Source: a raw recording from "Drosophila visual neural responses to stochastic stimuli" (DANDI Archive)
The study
The authors image motion-detection neurons in the optic lobe of living fruit flies by two-photon microscopy during visual stimulation. They alter ion channel expression in single cell types to ask how input timing relates to the speed tuning of direction-selective T4 (light edges) and T5 (dark edges) cells.

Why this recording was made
It is one of many, and was not chosen for what it shows. By its label it is a genetic control: a female with the slo (slowpoke potassium channel) overexpression transgene but no target cell type. T4 and T5 express GCaMP6f, brighter when calcium rises. Left: fluorescence, fixed contrast. Right: dF/F against each pixel's 25th percentile in this clip, -66.8% (black) to +389.0% (white), dim pixels damped. The clip covers 0 to 59.69 s in 195 frames, each averaging 4 raw frames, so faster changes are blurred; times assume 13 Hz (a header says 3 Hz, taken as an error). It is the first 780 of 12762 raw frames. Scale and stimulus times are not stored; the session included sine-wave gratings. Stored frames appear motion-corrected; black margins and jumps can remain, and 53 raw frames were moved back. Stripes or uniform flicker are probably stray stimulus light. The picture may be rotated or mirrored.
Question for this movie: where and when, if at all, does T4/T5 calcium signal change during this minute in a control fly?

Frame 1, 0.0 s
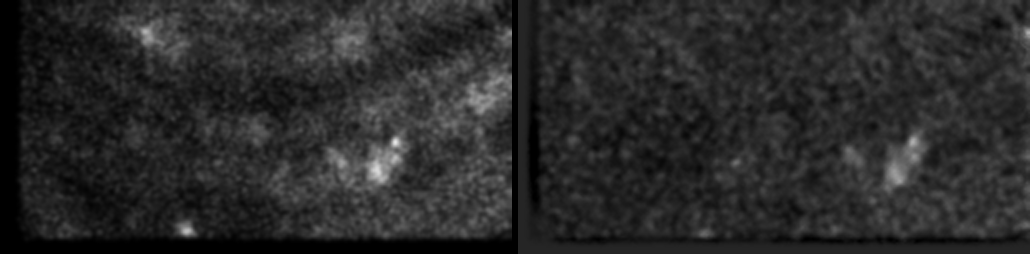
T4 and T5 neurons are the first cells in the fly's motion pathway whose output signals direction. T4 dendrites in the medulla compare light-edge inputs from neighbouring points in the eye, T5 dendrites in the lobula do the same for dark edges, and both send axons to the lobula plate, where four layers each represent one direction. Known work ties their preferred speed partly to input timing. Slo, a calcium-activated potassium channel, could alter that timing by helping to repolarise an input cell. This control carries the slo transgene without a target cell type, so it should show how the circuit behaves without the intended manipulation.

At the start, most labelled neurites sit near their low calcium level: the diffuse, banded neuropil is almost flat in dF/F. One compact cluster of processes is already above its own baseline, with a weaker patch beside it, so a few T4/T5 branches or terminals are probably active, whether visually driven or spontaneously. By contrast, the bright spots in the upper neuropil barely stand out in dF/F, which suggests dense or strongly expressing processes at rest. The frame alone does not identify the neuropil layer, separate T4 from T5, or reveal whether a grating is moving.

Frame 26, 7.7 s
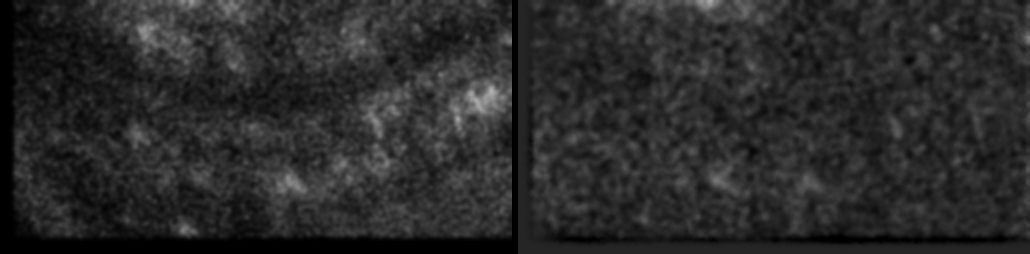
The active T4/T5 branches switched off quickly, and most of this interval is rest. The first cluster has lost nearly all its excess calcium by 1.2 s, and the neuropil then stays flat in dF/F through 6.5 s. A fall this fast fits a brief input that ended, with calcium pumped out and GCaMP6f releasing it. The upper bright spots persist through the quiet period, supporting the idea that they reflect dense or strongly expressing processes.

At 7.7 s calcium is up again, but elsewhere: most clearly in processes at the upper edge of the neuropil, and weakly in two patches lower down and a few thin processes between. The first cluster does not come back as a whole, so different branches appear to be recruited. Near-simultaneous rises at separate sites suggest that a visual stimulus has begun, and other flies in this dataset start responding at about the same point of their recordings, which spontaneous activity would not explain. A small tissue shift could contribute at the edge.

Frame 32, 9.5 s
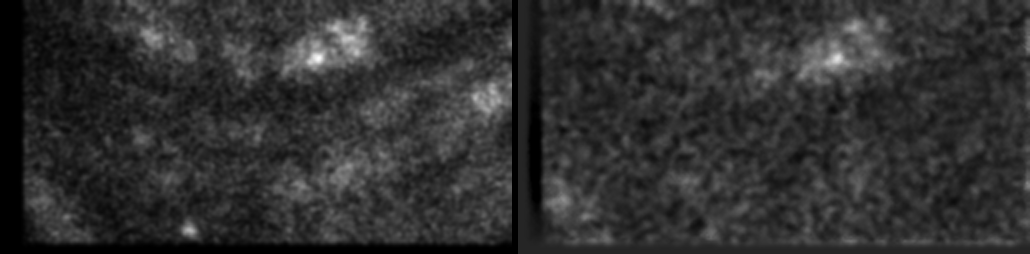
A stretch of the upper T4/T5 band is now held in a raised calcium state, unlike the first cluster, which faded within about a second. The upper-edge processes still lead at 8.0 s. By 8.3 s calcium has risen in this stretch and in a smaller neighbouring patch, while the upper edge weakens. The main stretch stays active and is strongest at 9.5 s, whereas its neighbour fades. This points to input that keeps arriving, since calcium would otherwise fall.

Within the stretch, compact spots brighten at 8.9 s, dim at 9.2 s and return as one peak at 9.5 s, perhaps individual terminals driven unevenly, though noise and small focus shifts could mimic this. The lower patches flicker and are nearly flat by 9.5 s, so the response is local. Because T4/T5 processes are arranged retinotopically, drive from one part of the visual field could explain that, but spontaneous activity remains possible. A weaker rise in the lower corner lies near the shifting margin and is less certain.

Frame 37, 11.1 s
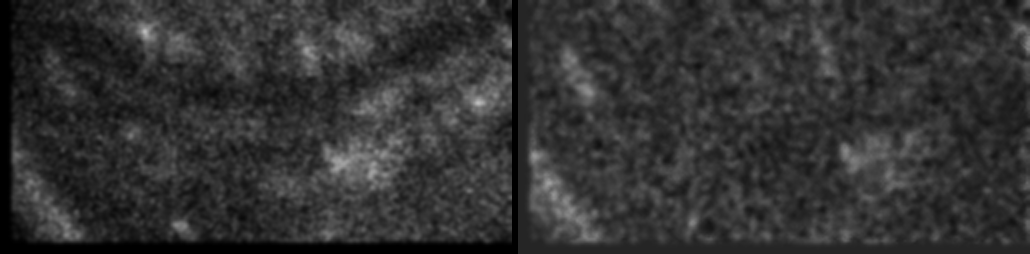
Activity has passed from the upper T4/T5 band to a patch in the lower band, across the dim gap between them. The upper stretch loses its compact peak by 9.8 s and sinks almost to baseline by 10.8 s, so its sustained drive has probably ended. The lower patch starts rising around 9.8 to 10.2 s, overlapping this decline, and is still raised at 11.1 s. The overlap suggests that different T4/T5 groups are driven in turn, rather than the whole population together. If the bands are different lobula plate layers, a change in motion direction could explain the switch; a different stimulated part of the visual field, or spontaneous activity, could too.

At 11.1 s a thin process near the opposite side brightens abruptly, and a narrow strand remains in the upper band; both are seen in only one frame. The lower-corner band has roughly doubled its resting fluorescence since 8 s. It is a curved strip set apart from the main neuropil, and it brightens in place while the resting bright spot beside it hardly changes, so calcium is probably rising there too, rather than the tissue merely shifting.

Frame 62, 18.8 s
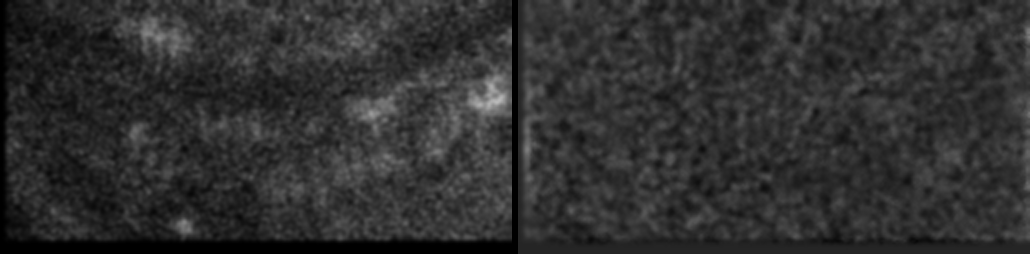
A narrow zone of activity sweeps across the T4/T5 neuropil, ending the bout that began by about 7.7 s. The thin process that had just appeared peaks at 11.4 s, at nearly three times its resting fluorescence. Processes further inward peak at 11.7 s and others near the middle of the lower band at 12.0 s, each fading within a frame or two. The lower patch peaks at 11.7 to 12.0 s, concentrated in a few compact spots, and is almost at baseline by 13.5 s. At 13.8 s a patch near the far side edge and the diffuse band in the other lower corner peak together. An edge crossing neighbouring receptive fields would drive terminals in just this order, because the lobula plate keeps a map of the eye. Other flies show a sweep of the same sense at the same seconds, so a visual stimulus is far more likely than spontaneous activity. The upper band is also raised from 11.4 to 12.3 s, so several bands can respond together, which weakens a switch in motion direction as the cause.

From 14.8 to 18.8 s there is no local response. The floor stays a little higher than before the bout, by a similar absolute amount in dim and bright tissue, so it is probably stray light from a brighter screen and not calcium. A light edge having crossed the screen would fit.

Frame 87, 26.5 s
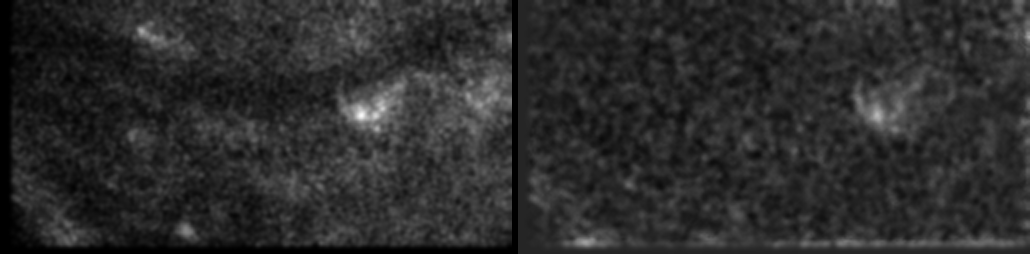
A second, weaker sweep crosses the T4/T5 neuropil after about nine seconds of rest, in the same direction as the one at 11.4 to 13.8 s. It starts at 23.7 s in a faint patch and thin curved processes low in the neuropil. The upper edge peaks at 24.3 s, and by 24.6 s a patch in the middle band has nearly doubled its fluorescence, with a haze below it. A compact spot with a short tail in the upper band follows, strongest at 25.2 s, and the middle-band patch peaks at 25.8 s. The steady progression along the bands fits an edge passing over neighbouring receptive fields, and other control flies show the same sweep at this time, so spontaneous activity is unlikely. By 26.5 s the upper spot is quiet, while the middle-band patch persists as a bright spot and fine arc, probably a few branches or terminals still driven.

The raised floor sinks from about 20 s and is back at its early level by 25 s, which suggests that the screen darkened. A dark edge would fit, so T5 cells may dominate this response. The corner band, strong in the first bout, responds much less here. The bright strip along the lower margin is probably tissue movement.

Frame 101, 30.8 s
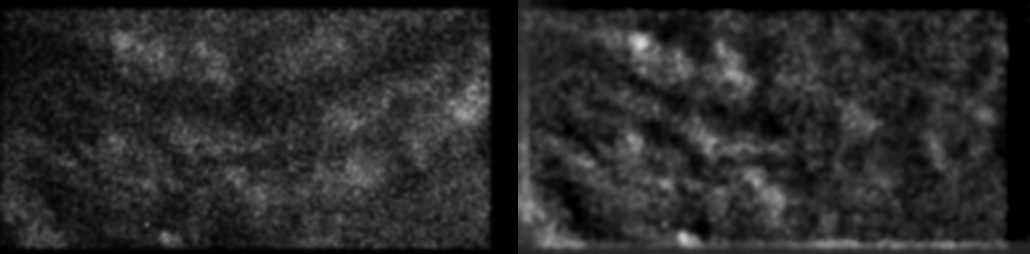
The second T4/T5 bout ends here: the middle-band patch loses most of its excess calcium between 26.5 and 27.1 s, a faint residue remains at 28.6 s, and the neuropil is flat by 30.2 s. The quick initial fall suggests that strong drive to these branches stopped, leaving calcium clearance and GCaMP6f unbinding to bring the signal down. The weak tail could be slow clearance or a little continuing input. As in the first bout, activity stays local and gives way to rest.

The widespread dF/F pattern at 30.8 s probably does not mean that the whole T4/T5 population has switched on. Its bright strands lie beside dark ones while the image is displaced, as expected when processes are compared with a neighbour's baseline. A similar pattern appears with the displacement at 29.2 s and is gone at 30.2 s. The fly's brain has probably moved. A second patch in the upper band is also visible in raw fluorescence at 30.8 s, so local activity or a focus change there remains possible.

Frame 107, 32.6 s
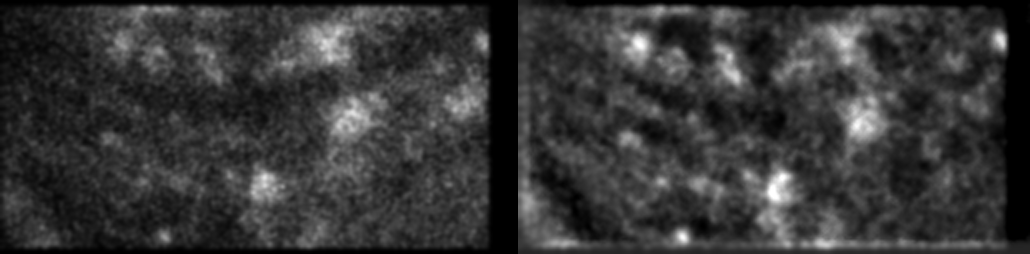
A third bout of T4/T5 activity is building, and several groups of processes are recruited in turn and overlap. A lower patch rises faintly at 31.7 s and clearly by 32.0 s, joined by a patch in the middle band that grows through 32.3 s. At 32.6 s the upper band brightens abruptly, while the lower patch tightens into a bright spot, probably a few strongly driven terminals or branches. Staggered onsets could reflect a moving pattern reaching different retinotopic positions, and other control flies also begin to respond by about this time, which favours a stimulus over spontaneous activity. The upper band's weaker rise at 31.4 s had faded by 32.0 s.

The tissue stays displaced, so the streaked dF/F pattern persists on the opposite side. The three patches strengthen against that fairly steady pattern and in raw fluorescence, which favours real calcium rises. The second upper patch seen at 30.8 s stays steady through 32.3 s, as displaced resting fluorescence would, but it strengthens at 32.6 s and may be starting to respond.

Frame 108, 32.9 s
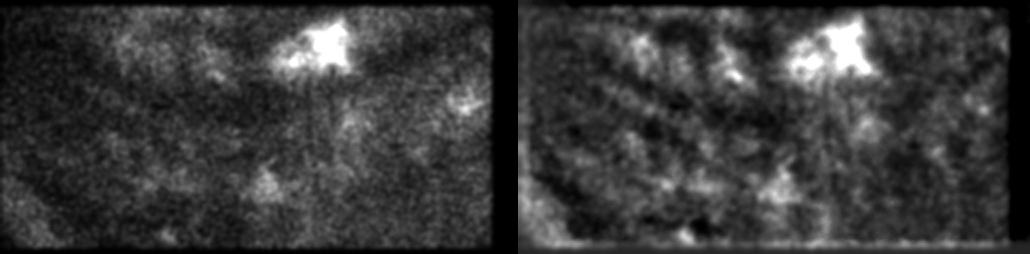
The third bout's activity shifts strongly into the upper T4/T5 band. Within one averaged frame, about 0.3 s, calcium there climbs from a modest rise to the strongest response so far, reaching the top of the dF/F range and also standing out in raw fluorescence. The response fills one large group of processes and a weaker neighbour, so many adjacent branches or terminals were probably driven almost together. Its sharp borders fit local retinotopic input rather than a population-wide rise.

Meanwhile, the middle patch loses about half its signal and the lower patch its bright spot, while weak signal appears further along the lower band, toward the corner band. Activity is therefore leaving some groups as it enters others, as a pattern moving from one group's receptive fields to the next would cause. A direction change could also do this. Faint strands below the upper patch may be connecting neurites. The tissue also shifts slightly, so a focus change could exaggerate the declines, but probably not explain so large and local a rise.

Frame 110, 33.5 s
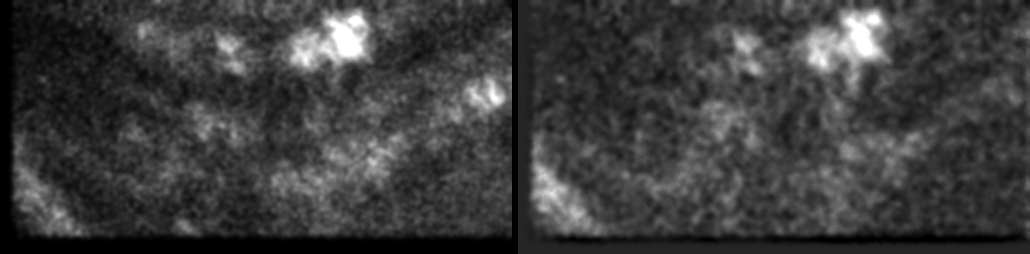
The active zone moves along the T4/T5 bands toward the corner band, the opposite direction to the sweeps of the first two bouts. In the upper band the large group is at its peak at 33.2 s and its neighbour climbs until the two nearly merge. By 33.5 s both have begun to fall, the large group shrinking to a compact core, while the small upper patch beyond them rises to its maximum, more than double its resting fluorescence. The middle band follows the same order: its first patch is nearly quiet at 33.2 s, and processes further along roughly double at 33.5 s. The corner band brightens too. Falling behind and rising ahead in two bands is what an edge crossing neighbouring receptive fields in the reverse direction would produce, and other control flies show the same reversed sweep at these seconds. The lower band also rises, but broadly and weakly.

The tissue moves back toward its resting alignment, and most of the streaked dF/F pattern disappears, confirming that it came from displacement. The small upper patch strengthens after realignment, so by now it is a real calcium rise.

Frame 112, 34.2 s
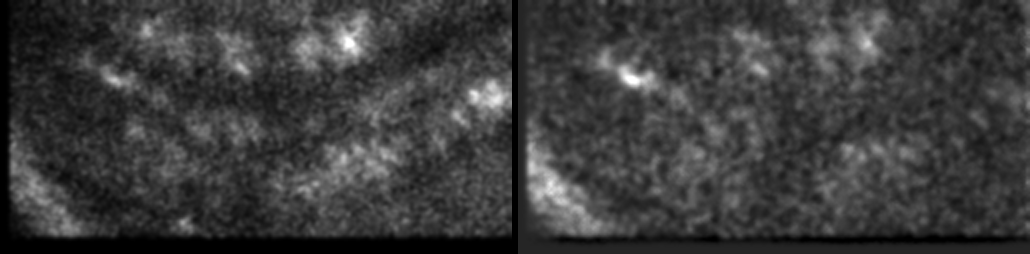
The reversed sweep reaches the far end of the T4/T5 neuropil, near the corner band, as the upper band's response runs down. The upper group falls from the top of the dF/F range at 33.5 s to a small, modestly raised core at 34.2 s, and its neighbour declines in parallel. Such a quick fall fits calcium clearance and GCaMP6f unbinding with little new input. A short strand below the core fades alongside, supporting my guess that it is a neurite connected to the group. The small upper patch weakens after its peak.

At the leading end, a thin process toward the corner-band side switches on: it is barely raised at 33.8 s and more than triples its resting fluorescence at 34.2 s, in a bright spot with a fainter tail. Because the middle-band signal had been moving steadily toward it, this process is probably the next retinotopic position reached by the same edge, and a separate spontaneous event is less likely. The corner band is strongly raised, in place and over several frames, so calcium has probably risen there as well.

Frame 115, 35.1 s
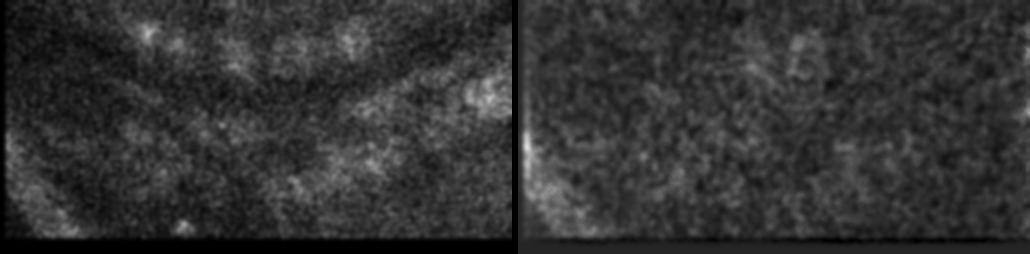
The third T4/T5 bout is ending, and the neuropil is returning to low calcium almost everywhere. The thin process that had just switched on loses its bright spot by 34.5 s, leaving a faint line of weaker signal, and is at baseline by 34.8 s. Its drive was therefore probably a single brief input, with calcium clearance and GCaMP6f unbinding following, as expected when an edge passes once. A drop this fast could also partly reflect the process leaving focus. The upper band's core also disappears by 34.5 s, whereas the small patch beside it holds a weak spot until 34.8 s and still leaves a faint haze at 35.1 s, so the branches switch off at slightly different times.

The corner band dims more slowly, in raw fluorescence as well as dF/F. Because it dims largely in place, this is probably real calcium decay. The bright strip left along the margin may be an edge effect of tissue movement.

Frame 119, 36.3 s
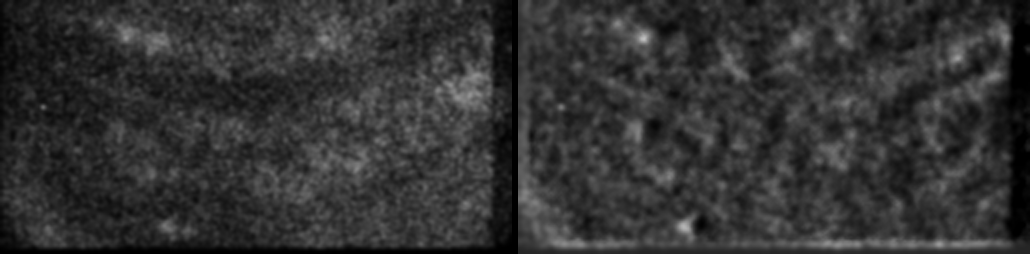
The T4/T5 population completes its return to rest. The upper band still holds a faint haze of excess calcium at 35.1 s, which thins through 35.7 s and is gone by 36.0 s, when dF/F is flat across nearly the whole neuropil. This faint tail after the fast fall fits residual calcium being cleared and GCaMP6f unbinding, without strong new drive.

The corner band dims more gradually, in raw fluorescence too, leaving only a weak trace at 36.0 s. A slow calcium decay is the likelier reading, but a gradual focus change at this edge could look similar.

The sudden dF/F pattern at 36.3 s is probably not a fourth bout. The whole tissue has jumped sideways, and a resting bright spot low in the neuropil now makes a bright-dark pair, while raw fluorescence shows no clear local increase. A small response could be hidden in this pattern.

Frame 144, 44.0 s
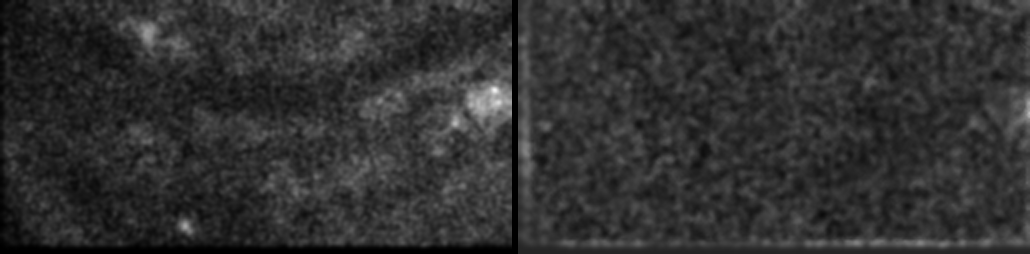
The T4/T5 population rests for roughly seven more seconds, then one group of processes at the side edge of the neuropil may begin to activate. By 37.5 s the tissue is back in alignment and the widespread dF/F pattern has vanished, which supports displacement rather than a fourth bout at 36.3 s. The sampled neuropil then stays flat through 42.8 s, with only bright strips along the margins, where tissue movement makes dF/F unreliable. Resting fluorescence persists, so the indicator is present and calcium is simply low.

At 44.0 s the edge cluster brightens in raw fluorescence, with a compact spot inside it and a smaller spot beside it, while the rest of the tissue barely moves sideways. Its dF/F rises only weakly. This could be newly arriving input to a few branches or terminals, whether visual or spontaneous. However, neighbouring processes also look sharper without clear dF/F rises, so a small focus change is a serious alternative.

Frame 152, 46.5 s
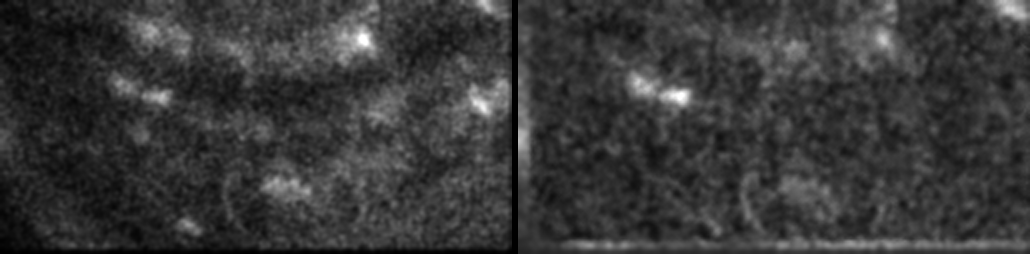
A fourth bout of T4/T5 activity begins here, and it recruits more separate sites at onset than the earlier ones. A faint lower-band haze, about a third above rest, has been present since 44.3 s. At 45.8 s calcium rises clearly in the upper band, and a bright arc appears in the upper corner. By 46.2 s two upper patches are raised. At 46.5 s a pair of compact spots just below the upper band switches on within about 0.3 s, nearly tripling its fluorescence, the strongest response in this interval and probably a few terminals or branches driven sharply. One upper patch fades as the other holds a compact spot, while a lower patch and a fine curved process also rise modestly.

Activation at several depths within a second fits a visual stimulus starting, and most other flies examined respond at nearly the same time, so spontaneous activity is less likely. In those flies activity sweeps toward the corner-band side; here the order across sites is mixed, although the sharp pair on that side does come after the first upper patch. Some focus change may help reveal the thin processes. The edge cluster's weak rise around 44.0 s is gone by 44.9 s, so it was a brief, small response or a focus change.

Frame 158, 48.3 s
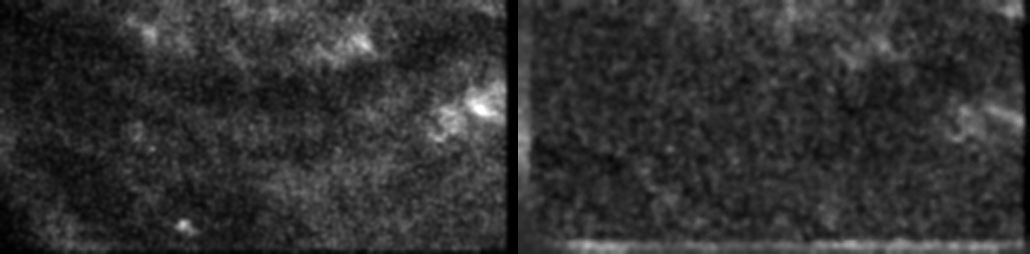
The fourth T4/T5 bout moves on to new branches rather than continuing where it began. The sharp pair of spots below the upper band drops to a faint line by 46.8 s and is gone by 47.1 s. So fast a fall suggests a brief input, but the fine curved process fades alongside, so leaving focus may have helped. The lower patch and an upper-band spot strengthen at 46.8 s, then decline, the lower patch reaching baseline by about 47.7 s and the upper spot leaving a weak haze.

At 47.4 s a branched cluster beside the edge cluster more than doubles its fluorescence within about 0.3 s, in raw fluorescence and dF/F. It holds at 47.7 s and weakens through 48.3 s, as expected if strong drive to a small arbor or a few terminals eases. The edge cluster joins it at 47.7 s, about half above its resting level, and stays there through 48.3 s; with the tissue otherwise steady this is probably a real calcium rise, although a focus change could contribute. The successive sites could reflect a moving pattern or spontaneous activity.

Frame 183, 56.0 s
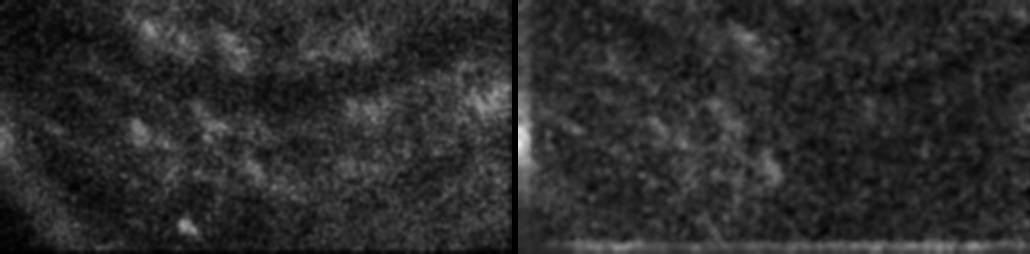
The fourth T4/T5 bout strengthens before it ends, then activity moves to processes in the opposite half of the neuropil. By 49.5 s calcium is high in the edge cluster, the branched cluster and a newly recruited neighbour further inward, in both raw fluorescence and dF/F. The branched cluster rises again from 48.9 s after its dip, so its drive had eased without ending. The inward group has dropped sharply by 50.8 s while the edge stays raised, and by 52.3 s little excess remains, so drive probably ended at slightly different times.

A compact middle-band group starts at 52.6 s and nearly doubles its fluorescence by 52.9 s. It holds to 53.5 s, by when a weaker upper-band patch and a thin neurite have joined it, and most of this has faded by 54.8 s. Other control flies show little at this time, so a spontaneous or local event is more plausible here than in the earlier bouts. At 56.0 s modest rises reappear in the upper patch and several scattered lower spots. Sharper thin processes suggest that focus also changed, making these weak rises less certain than the strong ones at 49.5 and 53.5 s.

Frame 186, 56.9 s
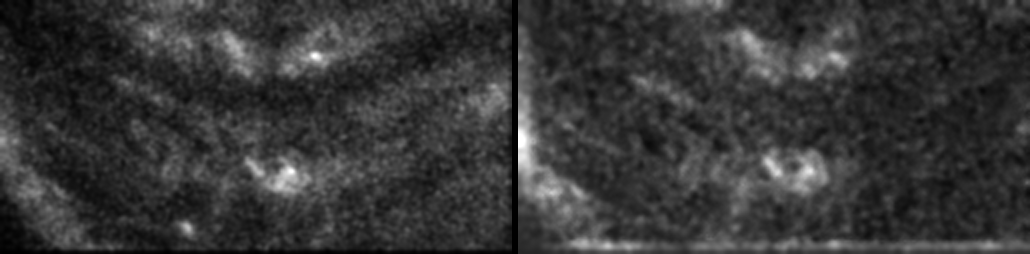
T4/T5 activity builds again here, and in both bands it extends along the band toward the same side. The upper patch strengthens through 56.3 and 56.6 s. At 56.9 s a neighbouring group with a bright compact spot joins it within about 0.3 s, while the first patch stays raised. In the lower band, several spots switch on at 56.3 s. The first ones then fade, and a cluster beside them becomes the strongest response by 56.9 s, also in raw fluorescence.

A resting bright spot nearby hardly moves, so sideways displacement cannot explain the shift. A pattern crossing neighbouring retinotopic positions would fit, as would spreading spontaneous activity; three or four averaged frames cannot decide. The upper patch and one lower spot, which I called less certain at 56.0 s, now look like the onset of this response.

A thin neurite also brightens, though focus may contribute there. The corner band roughly doubles in place, as it did in the first and third bouts, so its calcium is probably rising too.

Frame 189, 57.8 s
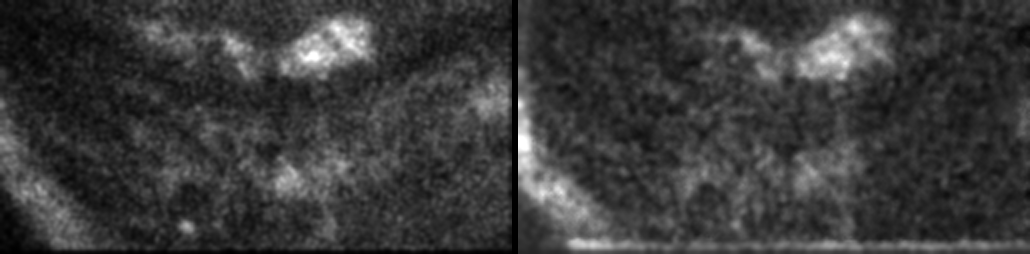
The upper-band T4/T5 response keeps growing while the lower one spreads out and dims. The newly joined upper group fills out around its bright spot at 57.2 s. It then extends further along the band, its far end becoming strongly raised by 57.8 s, while the core stays high and the first patch remains modestly active. Drive therefore probably continues as neighbouring terminals or branches are added. This spread toward the same side over several more frames strengthens the case for a pattern crossing retinotopic positions, though spreading spontaneous activity would still fit.

The lower cluster stays strong at 57.2 s and loses its sharp peak by 57.5 s, leaving a broader response that is still nearly double its resting fluorescence at 57.8 s. Its advance along the band has slowed without clearly stopping, so drive probably weakens or becomes shared among more branches there. The thin neurite fades at the same time, so a focus change may contribute. The corner band strengthens further, in place.

